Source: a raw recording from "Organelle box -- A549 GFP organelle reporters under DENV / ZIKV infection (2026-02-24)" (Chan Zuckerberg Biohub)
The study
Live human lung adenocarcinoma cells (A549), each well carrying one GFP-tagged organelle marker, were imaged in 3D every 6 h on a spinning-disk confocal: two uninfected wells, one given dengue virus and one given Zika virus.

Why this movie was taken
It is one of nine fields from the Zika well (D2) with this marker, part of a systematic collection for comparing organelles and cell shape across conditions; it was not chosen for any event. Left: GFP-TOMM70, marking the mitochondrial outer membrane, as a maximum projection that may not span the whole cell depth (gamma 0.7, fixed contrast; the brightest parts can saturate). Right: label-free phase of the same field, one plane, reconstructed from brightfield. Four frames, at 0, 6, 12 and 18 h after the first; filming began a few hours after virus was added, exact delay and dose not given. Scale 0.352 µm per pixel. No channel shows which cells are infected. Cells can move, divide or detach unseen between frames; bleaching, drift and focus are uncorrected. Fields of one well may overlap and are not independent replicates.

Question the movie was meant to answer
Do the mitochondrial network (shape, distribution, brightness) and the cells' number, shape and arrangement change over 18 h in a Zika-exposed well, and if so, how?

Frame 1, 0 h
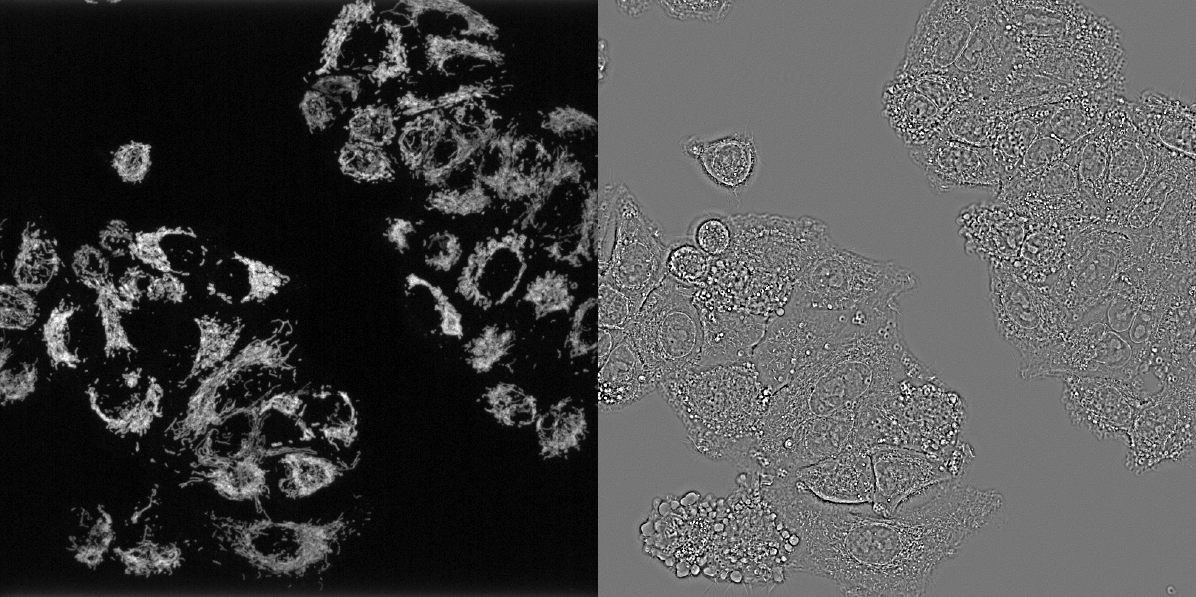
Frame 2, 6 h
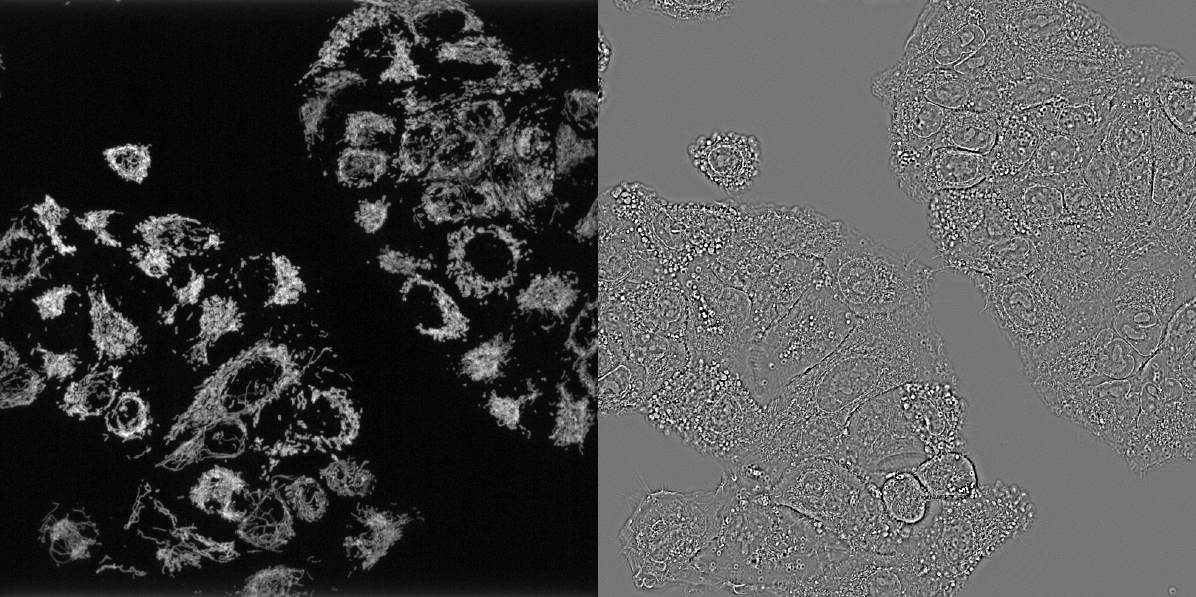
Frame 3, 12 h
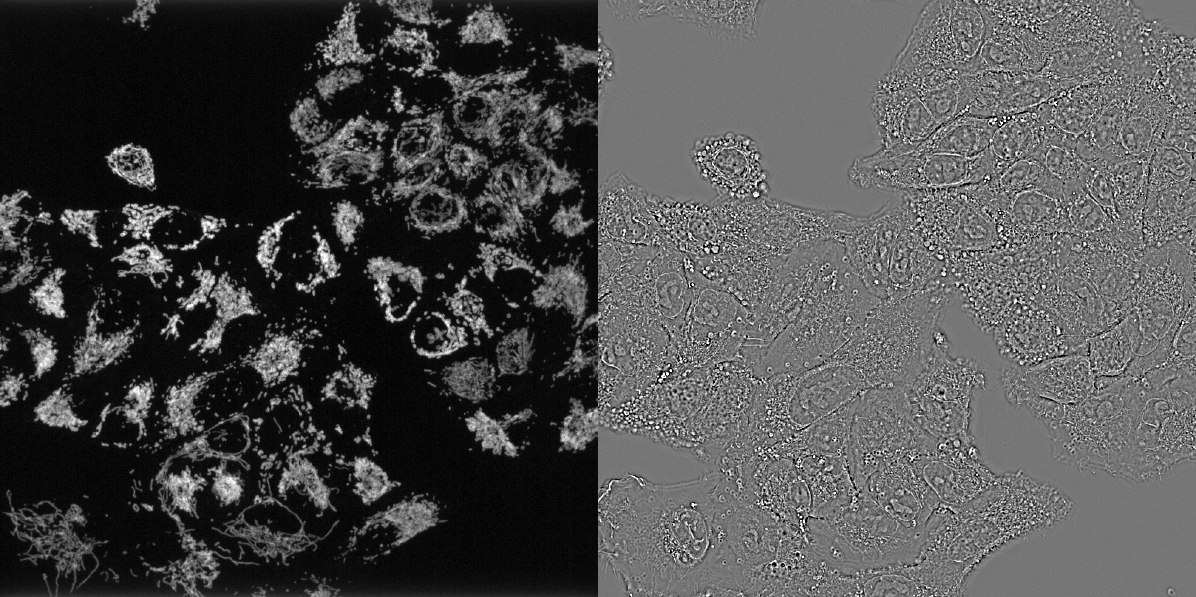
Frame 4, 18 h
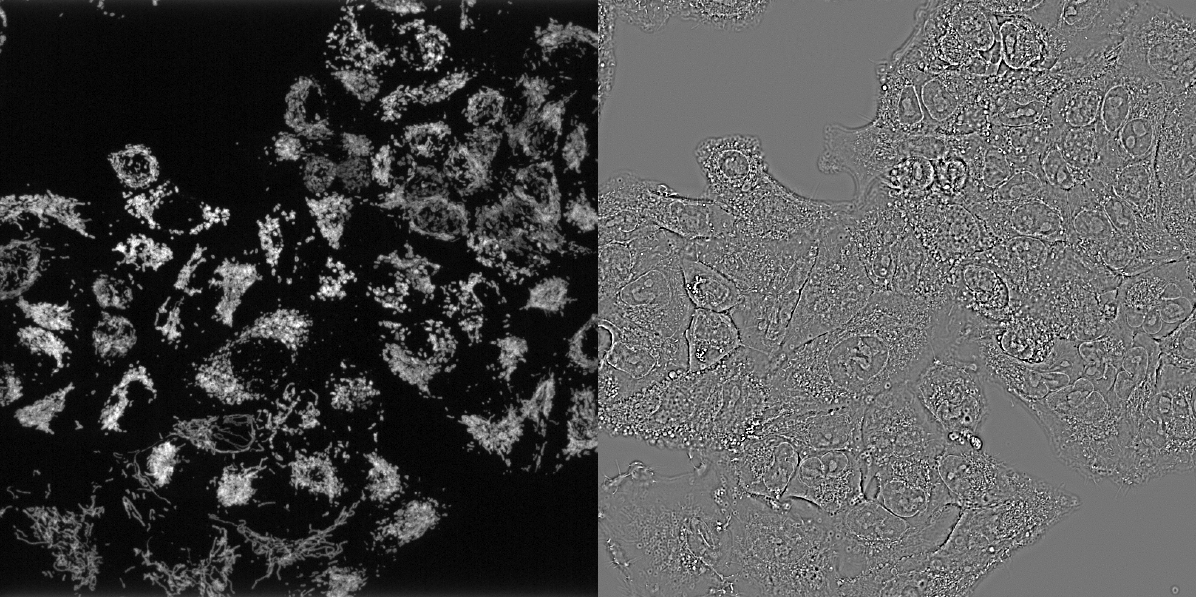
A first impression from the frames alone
Two touching cells diverge: one breaks its network into granules in place, its neighbour keeps threads. Seen: at 0 and 6 h the large cell has long, aligned filaments running along its nucleus. At the same place, around a similarly large nucleus, rods appear at 12 h and granules at 18 h. The granules still lie in two lobes joined by an arc around the nucleus, close to the former layout, while the adjoining cell keeps fine threads throughout. Inference: fission probably outpaced fusion without collapse of the microtubule-based layout, and the trigger acts within single cells, because a shared medium or contact cue should have reached both. Uneven infection would fit, as would a difference in cell cycle, stress or reporter level. Identity across 6 h gaps rests on position and nuclear size.

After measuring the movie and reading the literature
Touching cells differ as one mitochondrial network fragments
In a dish given Zika virus, one large lung-cancer cell's long mitochondria broke up into grains that stayed around the nucleus, while the cell touching it kept its thin threads; grainier mitochondria also became more common in all three Zika fields examined and not in two uninfected fields, but nothing shows which cells were infected.

Whether either cell is infected cannot be tested here: there is no viral stain, no 3D stack and no film between the 6 h frames. What can be shown is the change in shape.

In one touching pair, the upper cell, with an unusually large nucleus, has long parallel filaments at 0 and 6 h, rods and grains at 12 h, and grains at 18 h, still in two lobes joined by an arc. The cell below keeps fine threads. Local alignment falls from 0.50 to 0.38 in the upper cell and ends at 0.51 in the lower one; redrawing the outlines does not close the gap. Blur pushes the measure the other way and saturation is negligible. A projection could make end-on tubules look like grains, but the neighbour, in the same projection, does not change. Isolated mitochondria near the upper cell are too few to confirm shortening. Identity is inferred from the nucleus and constant neighbours.

The setting is shared by other fields. From 0 to 18 h, low-alignment tiles rise in 3 of 3 Zika fields (23 to 47%, 30 to 48%, 29 to 39%) and in the 1 dengue field (26 to 37%), and stay flat in 2 of 2 uninfected fields. The Zika fall persists at matched density. In a second Zika field one cell falls from 0.48 to 0.38 while a nearby network cell stays near 0.47; a large network cell in an uninfected field stays at 0.50-0.54.

One test went against specificity. Over 0-18 h neighbouring windows diverge more often in Zika fields (12.5-16.8%) than in uninfected ones (5.2-8.1%), but over 6-18 h the ranges overlap (8.0-12.7% and 10.4-15.5%). So disagreement between neighbours is not in itself a sign of virus; the overall shift is the better evidence, and it rests on one Zika well.

I favour infection-linked fragmentation reaching cells at different times, at about 60%. Cell state, uneven stress and reporter level remain. The first reader's mechanism is only partly supported: breakup implies that division outpaced fusion, but not which changed; microtubules were not imaged; and neighbours may answer one shared cue differently.

No paper comes with the record. The nearest, PMC7785723, already reports Zika-induced fragmentation that scales with viral protein in fixed neural cells, and dengue is known to impair mitochondrial fusion in A549. What is left is one live, same-cell example in Zika-exposed A549. Staining both cells for viral protein would decide it.

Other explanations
1. Cell-intrinsic state (large cell, metabolism, stress, cell cycle), unrelated to virus: about 22%. For: granular and tubular cells coexist in uninfected wells, and windows diverge between neighbours there too. Against: losses as large as A's over 0-18 h are almost absent there (0-0.7%). Pre-mitotic fragmentation (PMC3542011, abstract only) fits poorly because the nucleus looks intact at 12 and 18 h.
2. Well-wide stress with uneven sensitivity: about 10%. For: one well per virus. Against: no rise in the two uninfected wells.
3. A different cell took A's place: about 5%. Against: large nucleus between constant neighbours. Untested between frames.
4. Focus, bleaching, projection or crowding: about 3%. Against: blur goes the wrong way; B shares each frame and projection; density-matched tiles still fall. End-on tubules not wholly excluded.
5. Reporter level: possible contributor. A is brighter than B throughout (85.8 v 60.2 at 0 h; 99.2 v 52.5 at 18 h). Against as a general cause: brightness and coherence are weakly and mostly positively correlated (rho -0.04 to 0.42), and in ZIKV4 the dimmer cell fragmented.

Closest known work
Nearest: PMC7785723 (opened, passages read): Zika fragments mitochondria into short rods and swollen puncta at 24 h in neural stem cells and SNB-19 cells; fragmented mitochondria lie in ENV-positive cells, the degree correlates with viral protein, and MFN2 falls. Same: phenotype and cell-to-cell variation. Differs: other cell types, fixed endpoints, infection stained.
PMC7381349 (opened): Zika at 48 h raises punctiform TOM20-stained mitochondria in RPE cells, 54% of cells fragmented. Differs: cells, time, fixed scoring.
PMC4696832 (opened): dengue protease cleaves mitofusins in A549; fusion impaired, short or fragmented mitochondria with active protease. Includes live MitoTracker filming of A549 with dengue. Same cell line; other virus.
PMC13288479 (opened): A549 with West Nile virus, mitochondria condense beside one-sided replication clusters at 30 h; not tested with Zika. Differs: A's grains stay in two lobes.
PMC7105029 (not in the open collection): elongation in Huh7 after Zika, as cited in PMC7785723; opposite direction.
Left as new: one live example of the same cell before and after, in Zika-exposed A549.

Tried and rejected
Connected-component skeleton length failed: dense networks merge, so it could not separate grains from filaments. Isolated-object length over whole fields hardly changed (ZIKV3 median 1.97 to 1.85 µm); the near-round share rose in ZIKV3 (0.30 to 0.43) and DENV8 (0.31 to 0.38) but not clearly in ZIKV4 (0.35 to 0.37) or ZIKV8 (0.38 to 0.39); uninfected fell (0.36 to 0.32, 0.32 to 0.24). Phase correlation for drift failed. Neighbour-divergence test did not single out Zika over 6-18 h. In ZIKV8 the near-round peak share fell from 12 to 18 h, 0.408 to 0.373, and coherence barely moved. Outlines are hand-drawn; tiles and windows are not tracked cells and the windows overlap, so no p-values.

